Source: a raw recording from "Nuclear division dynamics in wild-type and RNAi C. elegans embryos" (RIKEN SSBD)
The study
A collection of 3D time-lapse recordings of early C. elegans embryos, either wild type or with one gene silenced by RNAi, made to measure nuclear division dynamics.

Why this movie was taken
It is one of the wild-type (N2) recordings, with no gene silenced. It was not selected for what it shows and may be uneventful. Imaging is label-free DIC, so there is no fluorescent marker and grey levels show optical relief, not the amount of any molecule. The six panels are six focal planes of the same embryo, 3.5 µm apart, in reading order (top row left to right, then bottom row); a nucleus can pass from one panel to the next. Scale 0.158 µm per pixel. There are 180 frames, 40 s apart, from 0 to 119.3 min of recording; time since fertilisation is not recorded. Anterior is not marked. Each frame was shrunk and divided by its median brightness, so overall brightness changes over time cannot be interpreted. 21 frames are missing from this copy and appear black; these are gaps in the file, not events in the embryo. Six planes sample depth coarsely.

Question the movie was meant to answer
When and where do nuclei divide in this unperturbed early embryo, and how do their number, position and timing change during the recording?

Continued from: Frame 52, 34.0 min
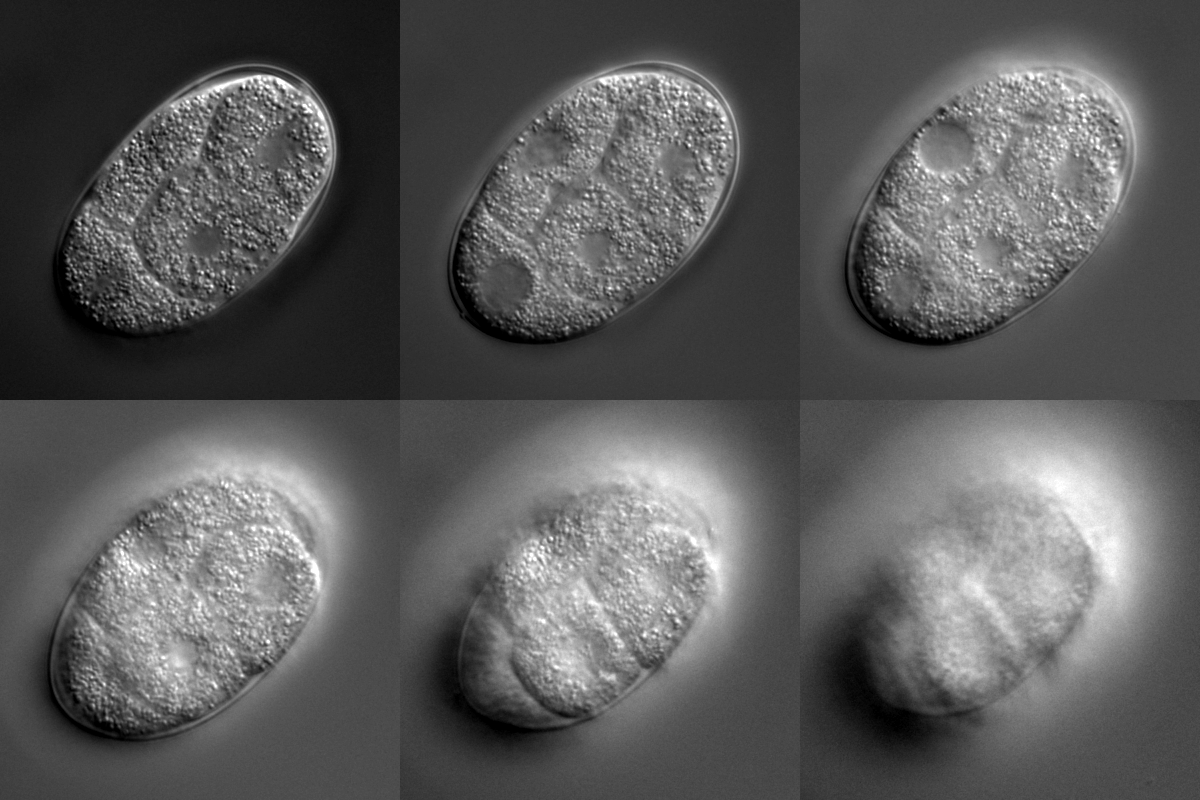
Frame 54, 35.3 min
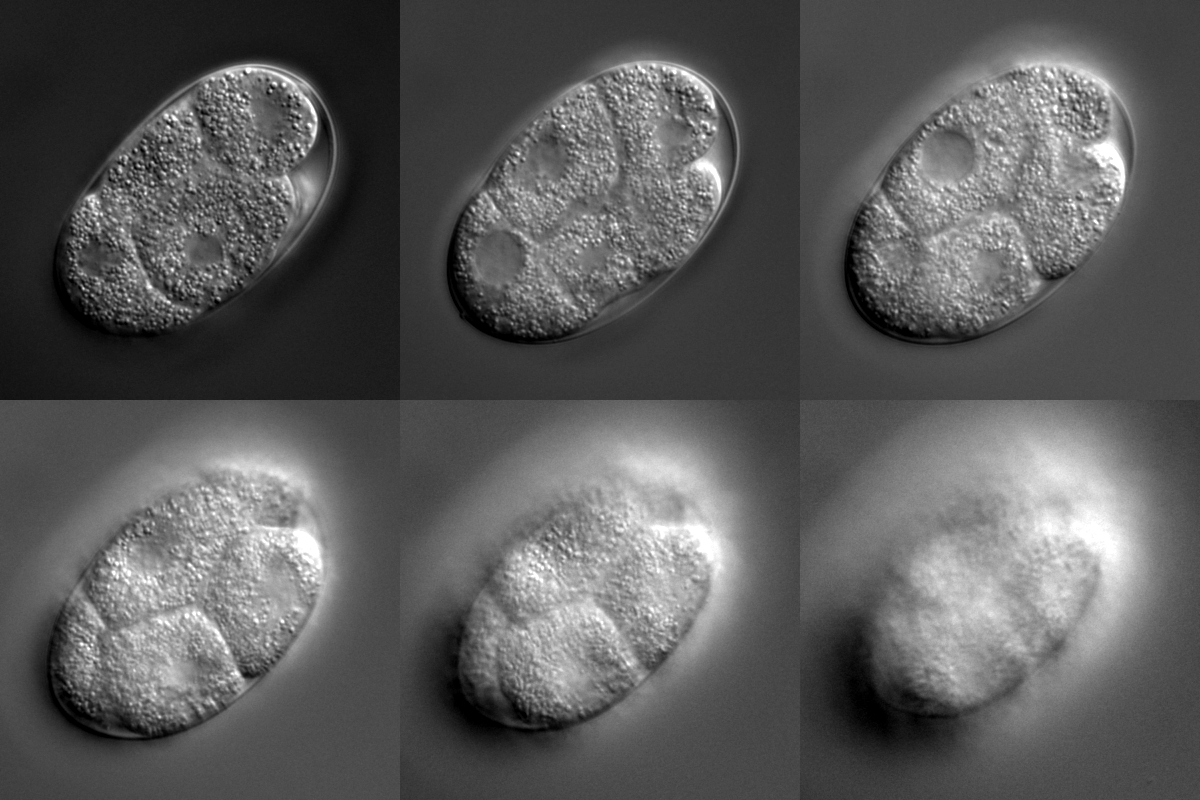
The two AB daughters are completing cleavage together, each splitting through depth into a shallow and a deep cell. ABa's furrow deepens from the anterior surface between 34.7 and 35.3 min, leaving a rounded shallow daughter and a deep one. ABp divides in step: its deeper half gains its own boundary while its outer, dorsal flank indents between the halves. The clear zones at the two depths shrink into small discs, probably re-forming nuclei.

Large intact nuclei persist in P2 and EMS, showing that they lag. This synchrony of the AB pair against their P1-derived neighbours keeps each lineage on its own clock.

ABa's daughters are skewed, the shallow one lying more anterior. In other embryos, chiral cortical flow accompanies a skew of about 20° in both AB daughters, clockwise as seen from the dorsal side, and sets embryonic handedness (PMC4269833). That skew carries the left daughter anteriorly, so this one has the normal handedness if shallow is left, as anterior and dorsal imply in an unmirrored view.

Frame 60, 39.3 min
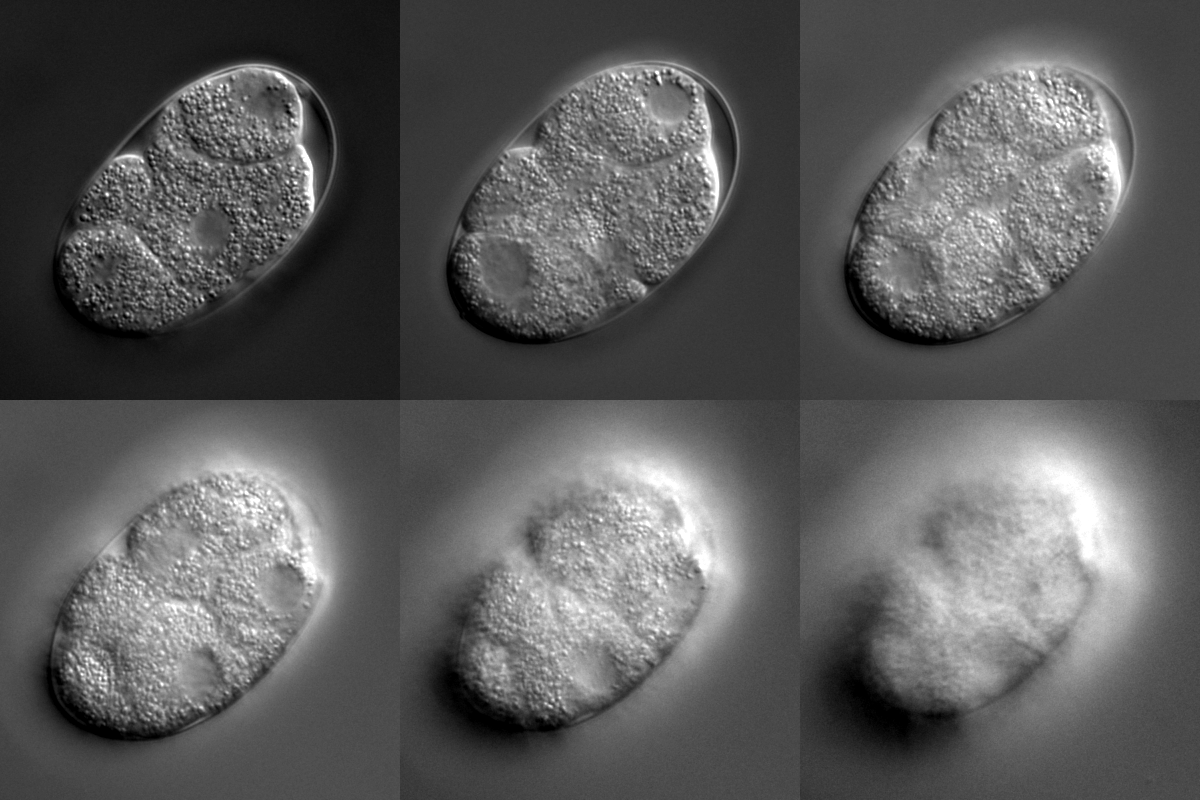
EMS now divides along the anterior-posterior axis, probably bringing the embryo to seven cells, while P2 still lags. EMS's large nucleus becomes smaller and less sharply bounded by 36.0-36.7 min and disappears by 37.3 min, as expected when its envelope breaks down. By 38.7 min a cleft indents EMS's outer flank, and by 39.3 min it separates anterior and posterior masses in the deep planes. Faint clear areas on either side are probably the re-forming MS and E nuclei, though I cannot trace a boundary fully between them. EMS follows the AB daughters by roughly 4 min, as expected for this lineage.

The posterior product, presumptive E, remains against P2. In other work, Wnt and Src signals from P2 align this spindle and specify E as the endoderm founder.

All four AB granddaughters show nuclei, small and faint at first, then sharper by 39.3 min, indicating a return to interphase. P2 keeps a large intact nucleus, so its mitosis has not visibly begun.

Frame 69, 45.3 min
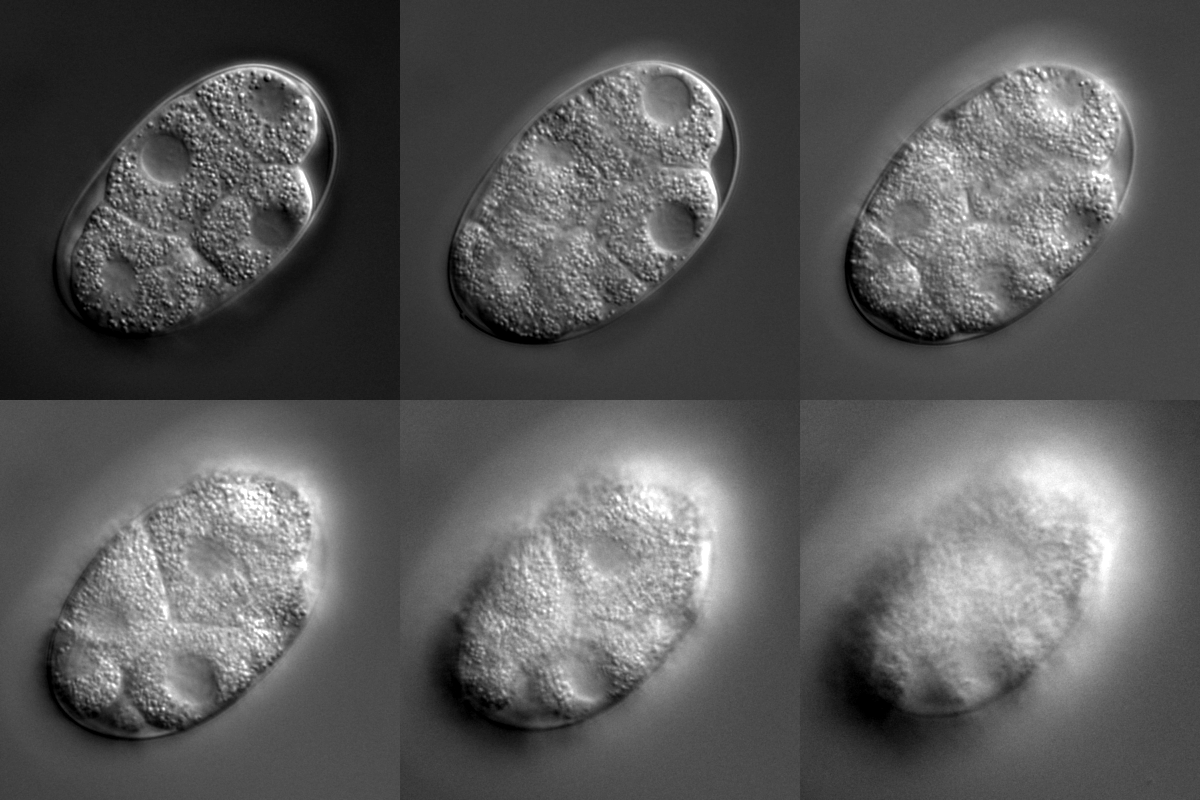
P2 completes its unequal division, bringing the embryo to eight cells. Its large nucleus is gone by 41.3 min, a cleft enters the posterior-ventral cortex by 42.7 min, and a boundary isolates a small cell by 44.0 min. This small cell is probably P3 and its larger sister C; P2 cleaved about 4 min after EMS and 7-8 min after the AB daughters. P3 lies beside presumptive E, which now has a crisp nucleus and clear walls, confirming EMS's division. In other work, P2 polarises in response to contact with EMS, placing germline P3 on that side.

Meanwhile, the shallow ABp daughter slides ventrally and anteriorly, a dorsal-anterior nucleus, probably that of ABa's deep daughter, rises from the third and fourth planes into the first two, and presumptive MS shifts dorsally. These coordinated directions suggest a partial roll about the long axis, but the deep ABp daughter hardly moves, so cells probably also rearrange individually. If the view is unmirrored, shallow means left, making the moving cell ABpl. Nuclei have enlarged in the AB granddaughters, with no new mitosis visible.

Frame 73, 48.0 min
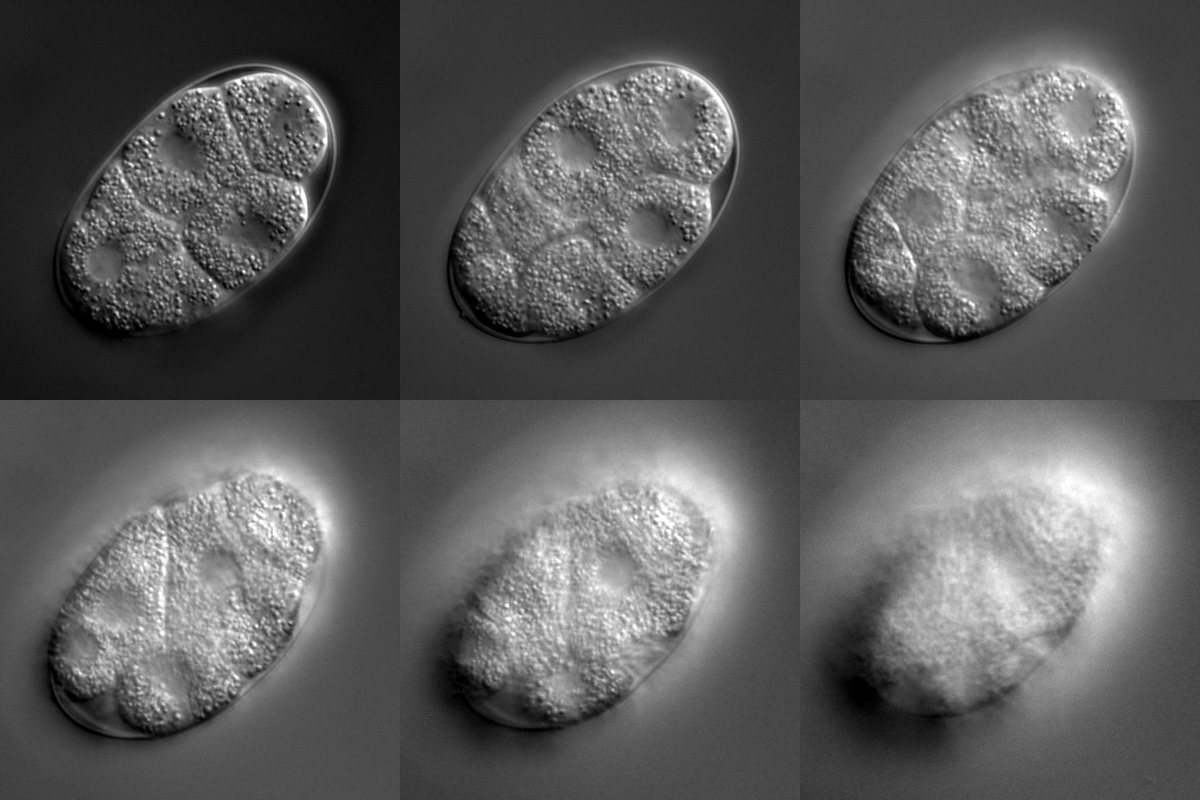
The embryo stays at eight cells while P2's daughters rebuild nuclei and the older cells repack. Presumptive C's diffuse clear area sharpens into a small disc in the shallowest plane, and P3 shows a clearer nucleus in the fourth plane by 46.7 min, supporting completion of P2's division.

ABpr, the deep ABp daughter, rises roughly one focal plane. Its nucleus, sharpest in the fourth plane at 45.3 min, is clear in the third by 48.0 min, and its rounded edge enters the second. ABpl's nucleus sinks as C spreads ventrally, which fits continued rolling, but ABar sinks too, so individual cell movements must contribute. Gaps under the shell narrow anteriorly and open posteriorly beside a cleft between ABpr and P2's descendants. Adhesion and cortical tension within the confining shell probably drive this exchange.

By 48.0 min ABal's and ABar's nuclei lose crispness in the second plane but remain visible in the third. They may be nearing mitosis, but sinking could explain this; no spindle or new furrow is visible.

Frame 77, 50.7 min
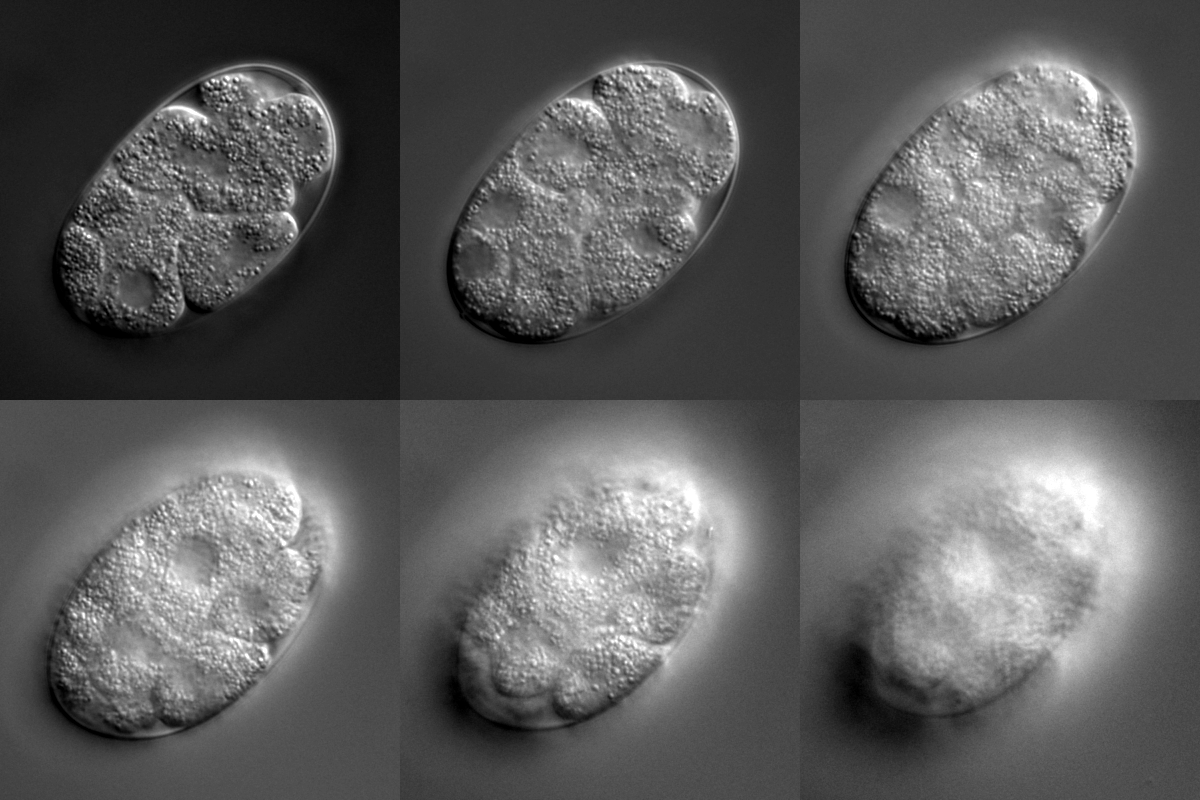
The AB granddaughters are dividing as a near-synchronous group, about 15-16 min after they formed, and the embryo is heading from 8 towards 12 cells. In ABar and ABpl, nuclear outlines give way to broader, stretched clear zones by 49.3-50.0 min, probably spindles. By 50.7 min the anterior cells have rounded into lobes separated by new clefts on both flanks, and paired lobes have formed at the deep posterior end, probably ABpr's daughters. Not every new boundary can be traced, so some furrows may be incomplete. This supports approaching mitosis as the reason ABal's and ABar's nuclei faded at 48.0 min.

MS, E, C and P3 keep smooth nuclei, preserving the lineage-specific lag.

The embryo also rolls: P3's nucleus rises about two planes and E's about one along the ventral flank, while shallow C moves dorsally and deep MS ventrally. Opposite movements at opposite depths fit rotation about the long axis better than individual migration. Mitotic rounding and elongation inside the tight shell probably drive or release it.

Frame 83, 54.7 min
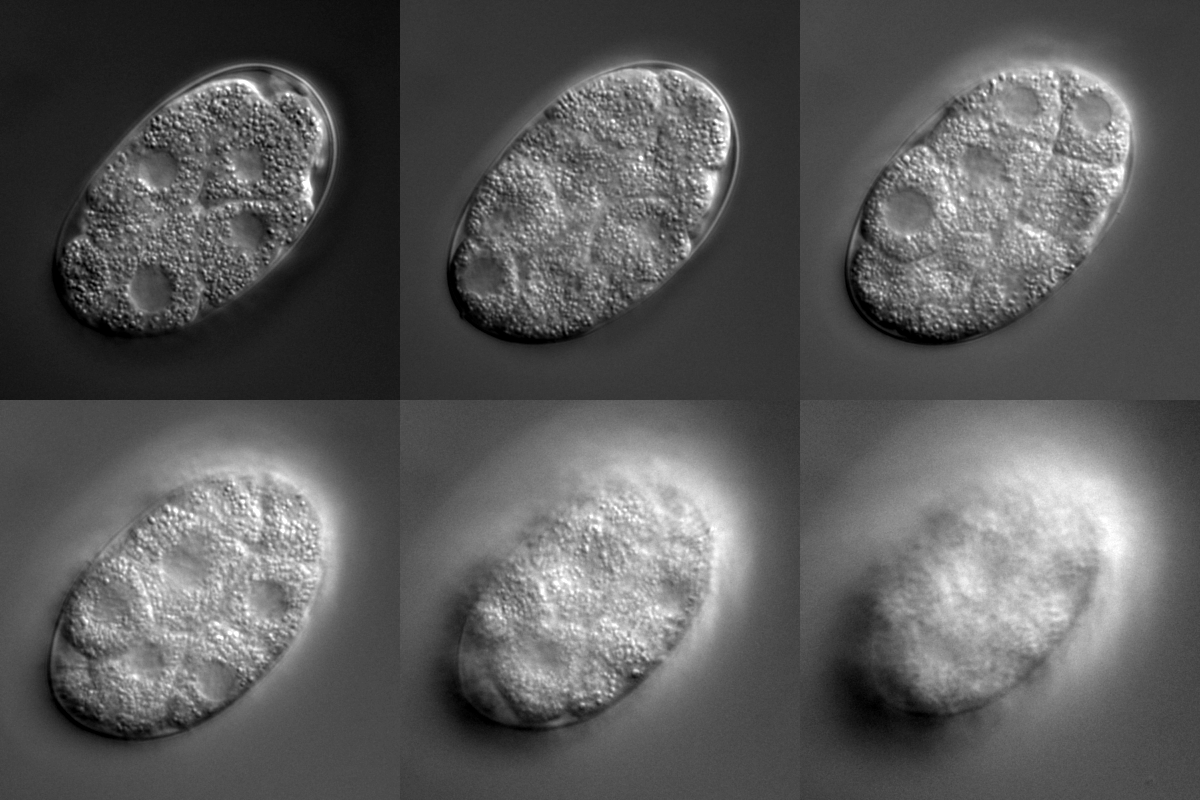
The AB granddaughters have finished dividing and re-entered interphase, bringing the embryo to 12 cells: eight AB-derived cells plus MS, E, C and P3. Across the focal planes I can now find eight smaller nuclei besides the four larger or previously tracked ones, though matching across planes leaves slight uncertainty. The paired posterior lobes each gain a nucleus from about 52.0 min, confirming them as probable ABpr daughters. Other AB nuclei sharpen through 52.7-54.7 min, consistent with envelopes re-forming and importing protein.

As mitotic rounding ends, the anterior lobes flatten together. Their outer clefts largely close by 53.3-54.7 min and straight cell walls appear, probably because cortical tension falls and adhesion spreads the contacts.

MS, E, C and P3 keep intact nuclei, so none has begun a visible mitosis. E's nucleus enlarges and shifts deeper and slightly inward, while MS's rises about half to one plane and P3's hardly changes depth. These mixed movements fit local repacking better than continued whole-embryo rolling; E's small shift is not evidence of gastrulation.

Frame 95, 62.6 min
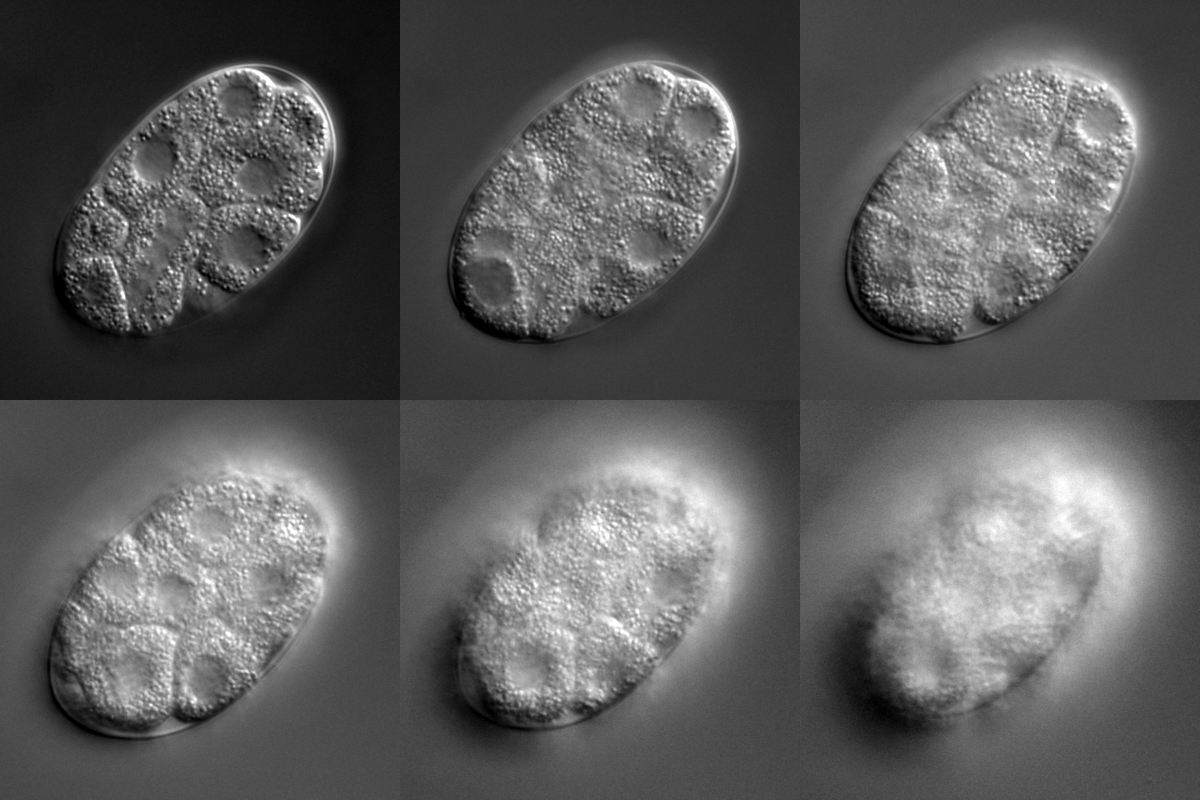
The non-AB lineages are dividing in sequence, MS, then E, then C, taking the embryo to probably 14 cells with a fifteenth forming. MS's nucleus gives way by 57.3 min to a stretched clear zone, probably its spindle, while a furrow cuts in from the ventral surface. That cleft is deep at 58.7 min and closes as the daughters flatten together. By 61.3-62.6 min small nuclei mark probable MSa anteriorly and MSp centrally.

E's nucleus is lost by about 58.7 min. New boundaries and small ventral nuclei suggest a posterior daughter nearer the shallow surface and an anterior, deeper one, but I cannot trace the whole cleavage. C's nucleus blurs at 60.0 min and becomes a long clear zone by 62.6 min, probably anaphase along the egg axis.

All eight AB-derived nuclei and P3's remain intact. One anterior-ventral AB nucleus rises about two planes as MS divides, probably displaced by MSa pushing forward beneath it. From other work, the E daughters later ingress to begin gastrulation; that is not yet visible.

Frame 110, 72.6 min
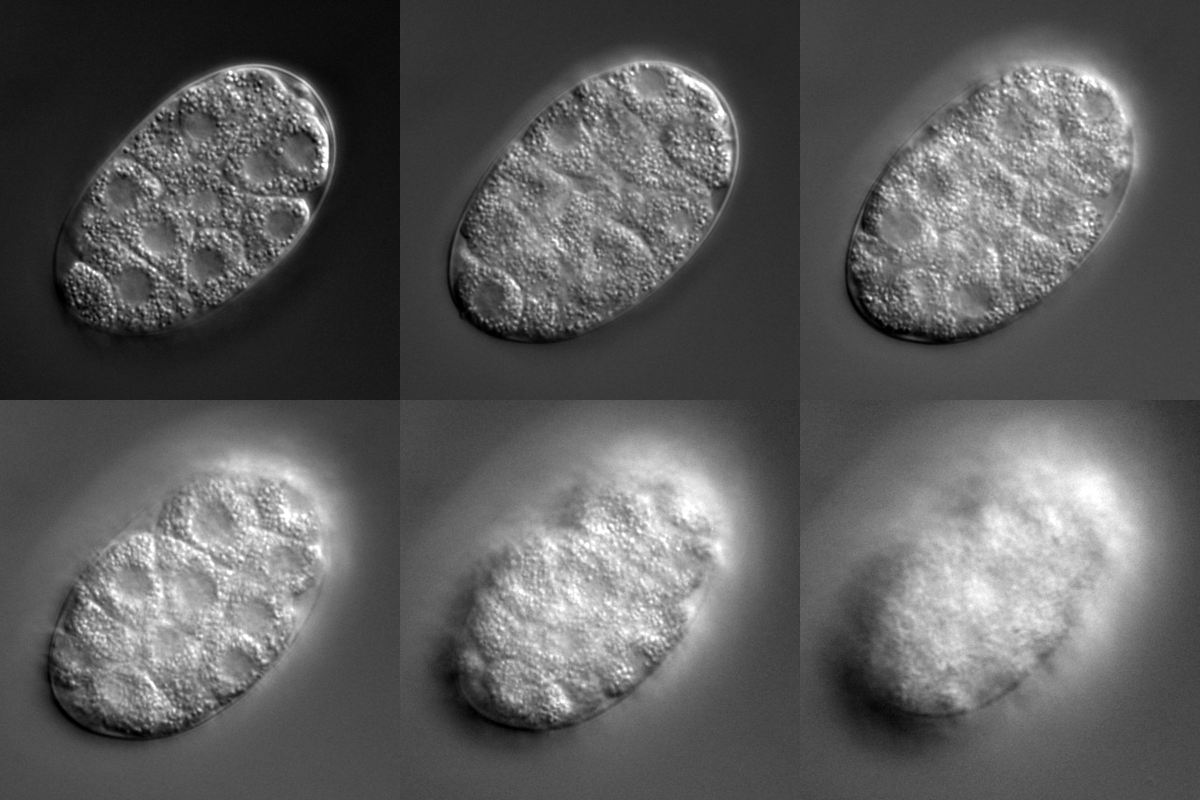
The AB lineage completes another near-synchronous round, taking eight AB-derived cells to about sixteen. Most large AB nuclei are still intact at 64.0 min; by 67.3-68.0 min the anterior shallow cells contain long clear zones, probably spindles, and the large deep posterior nucleus has gone. Small nuclei and new walls appear from 69.3 min and sharpen by 72.6 min. This round follows the last by about 18 min, against about 14 and 16 min earlier, so AB cycles are lengthening.

C probably finishes dividing first, with a boundary near its posterior part by 64.0 min. Presumptive MSa, MSp and Ea keep their nuclei throughout in the fourth plane, where they enlarge, so lineage-specific timing persists. P3's large posterior nucleus broadens at about 66.6 min, and a smaller, sharply walled cell replaces it by 68.6 min; a second, faint clear area then lies against the ventral shell about two planes deeper. P3 has therefore probably divided into D and germline P4, though I cannot trace the whole cleavage. The embryo has about 24 cells.

The posterior cleft closes as daughters repack. Ea shows no clear ingression.

